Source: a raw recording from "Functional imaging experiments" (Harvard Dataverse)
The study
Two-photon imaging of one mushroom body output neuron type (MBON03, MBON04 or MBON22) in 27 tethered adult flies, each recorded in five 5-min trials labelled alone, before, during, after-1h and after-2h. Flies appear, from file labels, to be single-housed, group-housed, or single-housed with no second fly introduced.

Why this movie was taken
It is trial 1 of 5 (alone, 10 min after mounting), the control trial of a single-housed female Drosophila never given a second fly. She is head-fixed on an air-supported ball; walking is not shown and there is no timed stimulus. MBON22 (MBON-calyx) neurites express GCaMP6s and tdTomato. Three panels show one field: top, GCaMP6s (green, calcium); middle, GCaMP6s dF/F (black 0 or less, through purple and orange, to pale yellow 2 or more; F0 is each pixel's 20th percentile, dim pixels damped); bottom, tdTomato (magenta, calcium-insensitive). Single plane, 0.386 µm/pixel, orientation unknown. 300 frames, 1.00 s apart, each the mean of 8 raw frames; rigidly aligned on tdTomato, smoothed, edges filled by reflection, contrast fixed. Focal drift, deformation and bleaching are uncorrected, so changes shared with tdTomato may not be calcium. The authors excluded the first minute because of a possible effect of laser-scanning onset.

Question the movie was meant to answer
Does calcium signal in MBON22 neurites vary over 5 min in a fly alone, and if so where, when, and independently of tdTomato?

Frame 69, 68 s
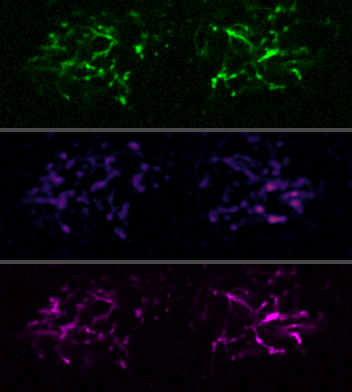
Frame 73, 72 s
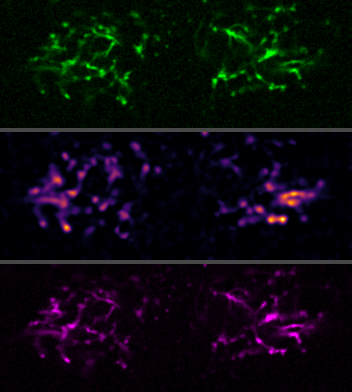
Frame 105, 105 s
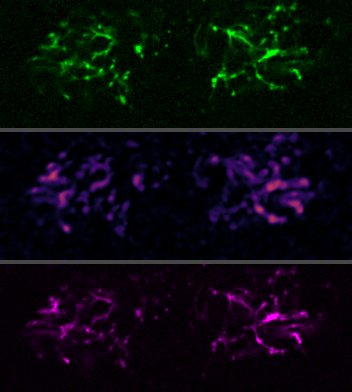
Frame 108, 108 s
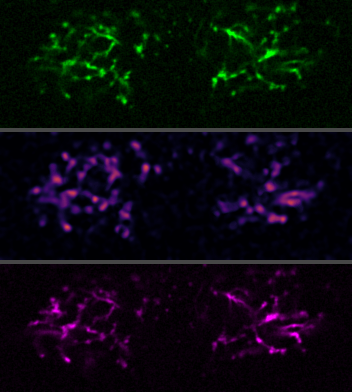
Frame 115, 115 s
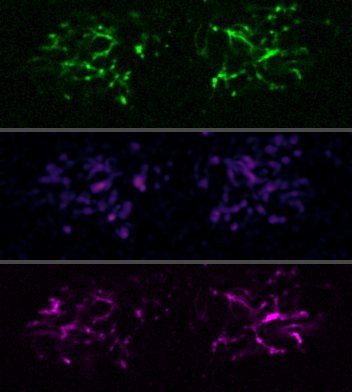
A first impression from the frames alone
Two neurite groups lie side by side with nearly independent calcium dynamics. Outer neurites vary about twofold in GCaMP6s relative to tdTomato, while inner neurites in the same arbor change by only a few percent; the two groups correlate at about 0.1. During the 75-80, 158-164 and 195-204 s events the plane changes little, yet only the outer group moves. If both belong to MBON22, its calcium is strongly compartmentalised. If not, the driver labels a second cell type, and an average over the whole field would mix two signals. The division recurs in three other trials of this fly.

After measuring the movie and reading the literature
Two labelled neurite groups with separate calcium signals
In five recordings of one fly, the outer branches of a supposedly single neuron type rise and fall about twofold in calcium signal while neighbouring inner branches, which carry far more calcium sensor relative to the red marker, do not follow; a second labelled kind of neuron is the likeliest but untested reason.

The cause cannot be tested in these files: no neurite is traced to a cell body, the genotype is unknown, only one plane and one fly are available, and my attempt to follow a branch across the border failed. What follows separates what is seen from that.

Seen: each of the two arbors contains a lateral and a medial set of neurites. Sorting spots by their static green-to-red colour alone, 111 of 113 lateral spot-trials follow the lateral calcium time course and 213 of 213 medial ones do not. At 30 of 30 large lateral changes bracketed by steady focus, the medial group changes by less than a fifth as much. The spots recur across five trials of one fly, so this is one animal's arbor measured repeatedly. Unsupervised clustering finds the same division. Regression with focus removed gives coupling near zero and registers an injected 10% link.

The first reader missed the colour difference. Green-to-red is bimodal, about four-fold apart, and the group ranges never overlap in stable frames. Allowing for bleedthrough keeps the gap. One cytoplasm should have one reporter ratio, so two labelled populations is the simplest account (inference, about 65%). One cell type with tonically high medial calcium remains possible (about 22%).

Measurements against a simple story: 58 intermediate spots are mixed. The medial group is not constant: it starts 28-45% low after scan onset in two sharp trials and drops about 24% in one, beginning as the lateral group rises. Raw medial range reaches 1.5-fold, and one trial has a high-pass correlation of 0.26. Only one of the three named events, 193-200 s, is in truly steady focus.

Could processing have made it? Eight-frame averaging, smoothing and rigid alignment act on both groups alike and cannot create two colour classes. Smoothing and optical section thickness can blend neighbours, which would weaken the split and produce intermediates. The per-pixel dF/F panel does mislead: high-baseline medial pixels look dark, and focus shifts late in the main movie look like medial activity. Contrast scaling per movie forbids comparing absolute ratios between trials, but not groups within one.

The nearest paper opened, Aso 2014 (PMC4273437), gives MBON22 bilateral crepine terminals and documents reporter-dependent extra cells in such lines, but no calcium. New here is only the case: two colour-distinct, nearly independent groups in one MBON22-labelled fly. A whole-field average would mix them; whether the authors' masks do is unknown, since the source paper was not found. Likely an ordinary labelling matter, useful as a caution.

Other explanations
1. One MBON22 type with compartmentalised calcium, medial branches tonically high (about 22%). For: GCaMP6s range could allow a 4-fold gap; local activity is known in APL; branches meet at a hub. Against: discrete colour classes, no range overlap, unequal tdTomato decay. Not excluded.

2. Near-saturated sensor hides the bouts in inner neurites (about 5%). Against: inner GCaMP is 28-45% low after scan onset in two sharply focused trials and drops about 24% in one, so it can fall; yet outer falls as deep as 46% leave no inner trace. Ceiling compression at the plateau itself is not directly tested.

3. Focus, motion, bleaching or processing (about 3% for the split). Against: 30 of 30 transitions with steady frames before and after; coupling near zero with focus PCs removed. For: focus corrupts the first minute and parts after 205 s in the main movie; 2 of 3 named events fall in less steady frames.

4. Left and right MBON22 cross, each feeding one lateral and the opposite medial zone (<1%). Left inner versus right outer is -0.25 to 0.19, outer left versus right 0.98-1.00.

5. Inner red largely bleedthrough (compatible with the main explanation). Outer dR/dG 0.12-0.28, an upper bound, versus inner R/G 0.34-0.45: up to about one third to 60% of inner red. This would widen the real colour gap.

Remainder (about 5%): other or combined causes.

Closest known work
Nearest opened: PMC4273437 (Aso 2014, passages read). Same: MBON22/MB-CP1, drivers MB622B and MB242A, one cell per hemisphere, bilateral crepine terminals, reporter-dependent off-target cells in such lines. Differs: anatomy only, no calcium, no second cell type stated for these drivers in the passages read. Left as new: in one MBON22-labelled fly, two colour-distinct neurite groups whose calcium is nearly independent over five trials.

- PMC4273436 (Aso 2014, passages read). Same: MB242A for MBON-calyx; warns of off-target and uneven expression. Differs: behaviour.
- PMC7541083 (APL, passages read). Same: local calcium inside one mushroom body neuron. Differs: non-spiking APL, activity decays with distance.
- PMC10225628 (larval calyx MBON-a1/a2, search abstract only). Differs: larva, odour responses.
- PMC10945696, PMC11778931 searched for MBON22 terms, no match.

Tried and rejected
- Tracing the right inner branch into the hub: the path jumped between neurites across a dim gap, so continuity is undecided.
- Mean-versus-amplitude line as a test of two cells: a graded cell with optical blur gives much the same line; not used.
- Fixed baselines for the three events misled (158-165 s outer ratio only +0.7%, inner -6.5%) because the outer group was already high at baseline; replaced by frame traces and all-transition counts.
- My first reading that epoch 4 shows both groups falling together: the inner drop actually begins as outer recovers.
- First run of one script gave no output and was repeated.
- Inner left-right correlation as proof of neural activity: shared bleaching and focus may contribute.

